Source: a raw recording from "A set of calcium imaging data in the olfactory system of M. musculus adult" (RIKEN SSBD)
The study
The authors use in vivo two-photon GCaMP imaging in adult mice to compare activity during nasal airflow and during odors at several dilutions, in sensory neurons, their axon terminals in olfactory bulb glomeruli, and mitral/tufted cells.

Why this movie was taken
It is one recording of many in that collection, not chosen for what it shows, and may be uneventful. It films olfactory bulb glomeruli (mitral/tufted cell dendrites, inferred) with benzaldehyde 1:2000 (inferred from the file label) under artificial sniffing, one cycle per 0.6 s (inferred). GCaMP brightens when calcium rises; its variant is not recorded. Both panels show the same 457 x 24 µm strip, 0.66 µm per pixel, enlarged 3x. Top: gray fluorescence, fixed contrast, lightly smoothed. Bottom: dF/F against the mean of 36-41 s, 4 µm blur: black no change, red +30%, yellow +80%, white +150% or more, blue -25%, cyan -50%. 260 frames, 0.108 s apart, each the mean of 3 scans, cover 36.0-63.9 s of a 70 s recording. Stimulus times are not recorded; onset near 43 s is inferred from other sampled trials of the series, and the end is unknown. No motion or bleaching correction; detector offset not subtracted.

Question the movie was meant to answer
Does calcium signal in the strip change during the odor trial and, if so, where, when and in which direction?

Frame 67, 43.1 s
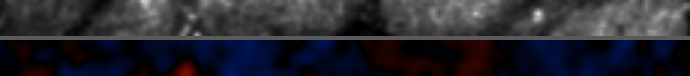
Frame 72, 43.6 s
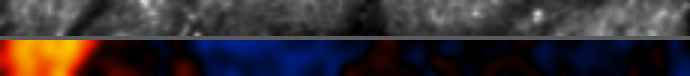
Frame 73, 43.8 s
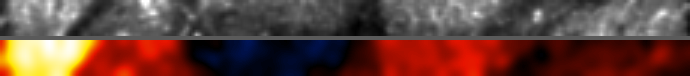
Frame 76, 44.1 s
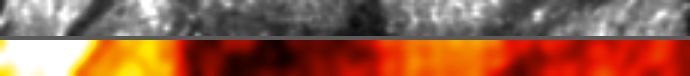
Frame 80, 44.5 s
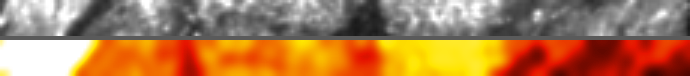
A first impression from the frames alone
One glomerulus is slightly below baseline, then joins nearly a second late. Frames: these tufts are below baseline at 43.6-43.8 s while glomeruli on both sides rise. They are still only slightly raised at 44.1 s, then strongly active at 44.5 s. The delay exceeds one sniff, and notes report that airflow alone drives the same tufts within the first sniff. Inference: benzaldehyde may at first antagonize receptors or recruit interglomerular inhibition that opposes mechanical input. The early dip alone coincides with an expected airflow trough, so the delay is the stronger evidence.

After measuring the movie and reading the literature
One glomerulus joins one sniff late
In one benzaldehyde trial, four of five glomeruli brightened on the first odor sniff, while the fifth showed little or no extra response until the next sniff about 0.6 s later, although in one airflow-only trial it responded on the first sniff.

The cause cannot be decided here. There is one odor trial and one airflow trial, no valve or flow record, and no image of the sensory terminals. One argument I had for a cause also failed when retested.

What is seen: in the odor trial, four of five glomeruli in the strip rose on the first odor sniff, with half-maxima at frames 72.8-73.8. The fifth, G3, just before the central gap, reached its half-maximum at 78.9-79.0. Against G2, G4 and G5 that is 0.55-0.60 s, about one 0.606 s sniff. It is shorter than 'nearly a second'. All 44 image columns of G3 show it and none of 105 columns in the others do; in the airflow trial none do. There G3 is the strongest responder and joins within about 0.1 s of its neighbours, with first-sniff means near +100% against +7% with odor. Motion, saturation, frame averaging, display blur and spliced frames do not explain it.

How silent G3 was is less certain. Raw brightness in the skipped sniff is +10.6%, above all 11 idle windows; subtracting the dark-gap haze in full makes it -4.7%, marginally below all 11. It lies near the idle range, with neither a weak response nor slight suppression excluded. The reported early dip falls at the predicted trough, starts before or with the first rise, and barely exceeds earlier troughs (-15% against -13%).

Why G3 waited is untested. My earlier evidence that its adaptation started one sniff late vanished when equal sniffs were compared: unshifted and shifted airflow traces fit almost equally (misfit 11-12% against 9-10%). Late arrival of effective drive, through delivery or odor build-up, remains the leading guess at about 40%. Against it, G2 and G5 are airflow-driven yet show almost no second-sniff step, and it is not known that the odor trial included a flow step. Transient inhibition by early neighbours follows at about 30%, supported by reports with benzaldehyde, but those neighbours are stronger on the second sniff, when G3 fires. Antagonism (12%) should persist with odor; a one-off (13%) cannot be tested.

The nearest opened paper, PMC12236928, reports suppression of late glomeruli's output cells within a sniff. What remains new is a full-sniff delay in one glomerulus that airflow alone drives at once. The probable source paper could not be opened and may plot this trace. Repeats with valve and flow records and terminal imaging would decide.

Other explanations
1. Transient inhibition between glomeruli recruited by early neighbours (about 30%). FOR: G1 rises first, past +400%; benzaldehyde-recruited suppression of later-activated output cells for over 180 ms is reported; G3 from sniff 3 matches the airflow trace unshifted at scale 0.94-0.99, as if input were normal. AGAINST: G1 and G4 are stronger on sniff 2, when G3 fires; after haze correction G3 is near its idle range, not clearly suppressed.
2. Receptor antagonism by benzaldehyde (about 12%). AGAINST: it should last while odor is present, yet G3 recovers on the next sniff.
3. One-off fluctuation (about 13%): with one trial it cannot be tested. AGAINST: G3 followed all later stimulus sniffs in both movies, with trough-to-peak at least 18%.
4. Sniff phase at valve opening (less than 5%): both trials start rising about 2-3 frames before the predicted peak, but valve times are unknown.
5. Imaging or processing artefact (less than 2%).
6. Early dip as true suppression: mostly the expected trough; slight suppression not excluded.

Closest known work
Nearest opened: PMC12236928 (passages read). Two-photon imaging with benzaldehyde; output cells of late-activated glomeruli are suppressed by earlier ones, for over 180 ms. Same: odor-dependent order and early neighbours. Differs: effects within one sniff, daughter cells, no airflow comparison.
PMC8059884 (passages read): odor- and glomerulus-specific latency, facilitation over sniffs, suppression mostly inherited from input. Differs: slower facilitation, no airflow-driven comparison.
PMC6597857 (passages read): latency diversity and rare suppression after single artificial inhalations.
PMC7335155 (passages read): antagonism in sensory neurons, odor against odor.
PMC3610170 (passages read): sniff-by-sniff habituation.
PMC3027679 (passages read): flow drives bulbar respiratory patterning in rat.
PMC13116878 (passages read): summarises airflow responses in about 50% of sensory and 80% of mitral glomeruli.
Inagaki et al. 2020 and Iwata et al. 2017: citations only, not read.
Left as new: one glomerulus in one trial joining a full sniff late to odor though airflow alone drives it on the first sniff.

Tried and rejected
Rejected as causes: motion or focus shift; local shift up to 0.4 displayed pixel occurred while brightness was changing. Saturation. Duplicated or spliced frames: smallest frame-to-frame change 4.98, median 6.07. Averaging: each frame is 3 scans (0.108 s), far shorter than a 0.55-0.60 s lag. The dF/F color scale and its 4 µm blur were not used; traces come from the lightly smoothed gray panel, whose smoothing cannot delay a 96 µm territory. Excerpting: baseline precedes onset by 7 s in both movies. One plane and a 24 µm strip: the rest of the glomerulus is unseen.
Withdrawn: the late adaptation clock, which did not survive scoring on equal sniffs. Same lag test elsewhere: G1 and G5 fit poorly at every lag, G4 slightly prefers no lag, G2 is unstable; the test cannot separate causes.
Not settled: haze correction, since the answer changes sign with its scale; texture projection was weak, coefficient 0.12 at frame 78 against baseline maxima to 0.15; offset timing.
A check failed and was repeated; a check was refused (no searches left); PMC6674558 unavailable.

